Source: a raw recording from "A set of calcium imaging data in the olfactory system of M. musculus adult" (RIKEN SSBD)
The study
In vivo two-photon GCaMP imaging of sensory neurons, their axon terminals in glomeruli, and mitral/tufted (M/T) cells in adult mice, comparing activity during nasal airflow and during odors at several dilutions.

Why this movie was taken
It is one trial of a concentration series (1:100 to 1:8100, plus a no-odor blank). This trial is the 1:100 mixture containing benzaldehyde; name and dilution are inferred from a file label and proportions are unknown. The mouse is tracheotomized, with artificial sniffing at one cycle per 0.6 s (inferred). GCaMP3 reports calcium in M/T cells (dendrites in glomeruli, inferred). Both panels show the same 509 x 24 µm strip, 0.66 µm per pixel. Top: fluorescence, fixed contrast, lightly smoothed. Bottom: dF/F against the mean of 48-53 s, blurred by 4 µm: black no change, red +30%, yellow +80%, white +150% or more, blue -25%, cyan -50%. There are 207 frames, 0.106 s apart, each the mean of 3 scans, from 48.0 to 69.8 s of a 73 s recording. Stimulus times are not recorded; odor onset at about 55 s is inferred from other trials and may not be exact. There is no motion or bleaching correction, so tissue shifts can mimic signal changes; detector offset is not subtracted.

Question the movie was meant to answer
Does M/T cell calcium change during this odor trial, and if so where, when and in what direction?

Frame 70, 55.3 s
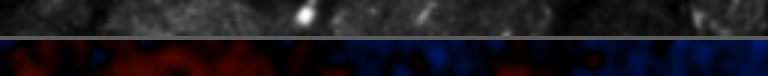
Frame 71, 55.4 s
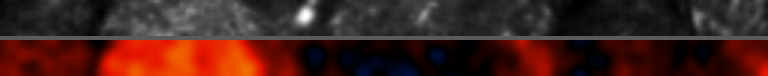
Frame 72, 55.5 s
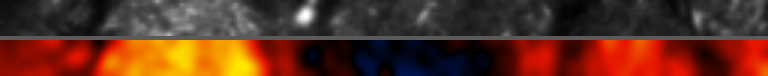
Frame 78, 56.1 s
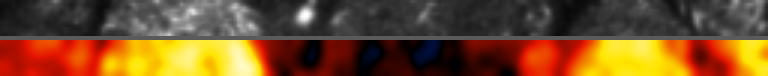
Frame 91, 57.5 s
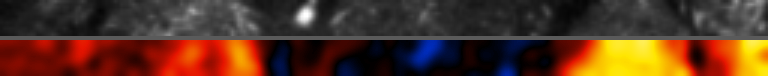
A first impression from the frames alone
Strong odor-time excitation reverses within one exposure into a border-limited dip with no sniff rhythm. Seen: M/T calcium jumps at 55.4 s, averages about 90% above baseline near 56 s, crosses zero by about 59 s and lies about 10-13% below baseline at 60.4-62 s. By then its 0.6 s rhythm is gone, while tissue on both sides still pulses well above baseline. The dip fills the glomerulus and stops at its edges, so bleaching or strip-wide focus drift is unlikely. The notes record a weaker reversal at 1:300 and none at weaker dilutions or in the blank. Losing even the airflow-driven part of baseline suggests that sensory input itself is blocked, not just that the odor-evoked extra has adapted. Inference: depolarization block or adaptation of sensory neurons, presynaptic GABA-B/D2 feedback, or direct inhibition of M/T cells. M/T calcium alone cannot separate them.

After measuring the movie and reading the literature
Strong odor excites, then silences, one glomerulus
In a single trial at the strongest odor dose, the output cells of one smell-processing unit in one mouse became strongly active, then over about four seconds fell below their resting level and stopped following the sniffs while the units around it kept pulsing; weaker doses of the same odor did this less or not at all.

What cannot be tested here comes first: only M/T calcium was recorded, once per dose, so the cause is inferred and the 1:100 event has no repeat.

In this tracheotomized mouse, air drawn through the nose makes M/T calcium pulse every 0.6 s before odor. At 1:100 one large glomerulus rises to about 150% above rest, then decays with a time constant near 1.25 s while odor is still on, crosses rest at 59.2 s and settles about 18% below it. Its rhythm drops from 6.5-7.9% to 0.8%, while surrounding tissue pulses at about 18-24%, and returns to about 5% after odor ends near 61.7 s. All 18 tiles of the glomerulus fall below baseline and 15 also lose the rhythm; none of 32 columns elsewhere does both. Registration does not remove the dip. The observation holds and is deeper than first reported.

Across the dose series the peaks are alike, but the late level runs -18, -4, +24, +56% and the late rhythm 0.8, 4.0, 16, 18% from strong to weak. The full event is therefore 1 of 5 trials, with a partial one at 1:300 (4 of 18 tiles). A sniff-locked after-response, missed before, follows offset at 1:300, 1:900 and 1:8100 but not at 1:100 or in the blank. The blank itself excites this glomerulus during the odor window.

I favour overload of the sensory neurons: adaptation or depolarization block removing odor and airflow drive together. At equal calcium levels of -9 to -13%, the rhythm is 1.3% during odor but 3.6-5.2% afterwards, so low calcium alone does not hide it. Against this: the after-response at 1:8100 follows no silencing; at 1:100 the rhythm returns while the mean stays low; and another patch falls further below rest while keeping some 40% of its rhythm. Inhibition within the bulb remains a serious rival at about 30%.

The probable source, Iwata et al. 2017 (Neuron), could not be read; its 'Fig6-S6' label suggests these trials are plotted. The nearest paper I opened, PMC4585128, attributes habituation of M/T glomerular calcium to sensory neurons. Lecoq et al. 2009, known here only through checks, reports fast peripheral adaptation at high concentration. What is left as possibly new is the loss of the airflow rhythm and the dose-dependent after-response, in one glomerulus of one mouse. Axon-terminal imaging in repeated, shuffled trials would decide.

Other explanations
1. Feedback within the bulb (presynaptic GABA-B/D2, or intraglomerular/lateral inhibition of M/T cells), about 30%. For: also dose-graded and glomerular; the mean goes below the pre-odor trough (5th percentile -7%); G2b and, at 1:8100, G2a show below-rest calcium with rhythm kept, so inhibition exists in this strip. Against: it must abolish the airflow rhythm in G1 alone and persist as the excitation that would recruit it wanes; the matched-level comparison argues against an indicator floor hiding the rhythm, though not against strong shunting or presynaptic inhibition.
2. M/T-cell depolarization block, about 5%. Against: block would be expected to keep dendritic calcium high (inference).
3. Cancellation between airflow-driven and odor-driven rhythms, about 3%. For: in the decline G1's rhythm sits about 130 degrees from its baseline phase. Against: amplitude falls smoothly with the mean and stays at or below 1.3% for over 1 s.
4. Focus shift, bleaching or processing artefact, about 2%. Against: borders, dose order, rhythm recovery, small shift.
5. Receptor antagonism between mixture components: not separable, proportions unknown.

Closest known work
Nearest opened: PMC4585128 (passages). M/T GCaMP2 glomerular responses habituate after 30 s odor; because nerve stimulation still works, the authors place this in the sensory neurons. Same: M/T glomerular calcium, odor-induced loss, peripheral account. Different: moderate concentrations, test pulses after the exposure, recovery over minutes. What is left as new: within-exposure fall below rest, loss of the airflow rhythm, and a dose-dependent after-response, each in one glomerulus.
Probably closer but not open: Lecoq, Tiret & Charpak 2009, 'Peripheral adaptation codes for high odor concentration in glomeruli' (PMC6666444). As cited by PMC4672005 (passages) and PMC4585128: strong, fast, peripheral adaptation at high concentration, lower concentrations mainly unaltered. It may contain more of this than I could see.
PMC11908152 (passages): nearly half of M/T glomeruli are non-monotonic with concentration, more so the sensitive ones; stated not to be rapid adaptation, and still excitatory.
PMC8474650 (passages): M/T output declines with repeated odor while input is stable; supports the bulbar rival.
PMC3578271 (passages): OFF responses in juxtaglomerular neurons.
PMC6397952 (passages): M/T cells signalling concentration decrements.
PMC7378796: OSN and M/T sniff locking.
PMC6597857: inhalation-linked suppression in M/T cells is sparse at 0.25 Hz artificial inhalation.
PMC9352350: OSN signals that decline before odor offset are rare and presumed adaptation.

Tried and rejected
- Lateral motion: registration leaves the dip at -17.8%.
- Defocus: body half-width constant; G1 correlation with baseline 0.93 during the dip, 0.95 later. Axial position itself not measured.
- Clipping: none in G1.
- Noise in the rhythm: 0.8% late against 6.5-7.9% before; the same measure finds about 18% in G2a.
- Raw-data reduction: averaging 3 scans to 0.106 s keeps over 5 samples per 0.6 s cycle and is the same for G1 and neighbours, so it cannot remove the rhythm in one place. The dF/F colour and 4 um blur were not used. The crop to 48-69.8 s hides any earlier drift and whether G1 recovers after 69.8 s. The strip is a thin section, so what lies above or below is unknown.
- Indicator floor as the sole cause of rhythm loss: argued against by the matched-level test.
- 'Strictly confined to one glomerulus': rejected for the dip (px 496-556 shares it), kept for dip plus rhythm loss (0 of 32 columns outside).
- 1:300 as a full reversal: rejected (4 of 18 tiles).
- Blank as a clean control: rejected, it responds.

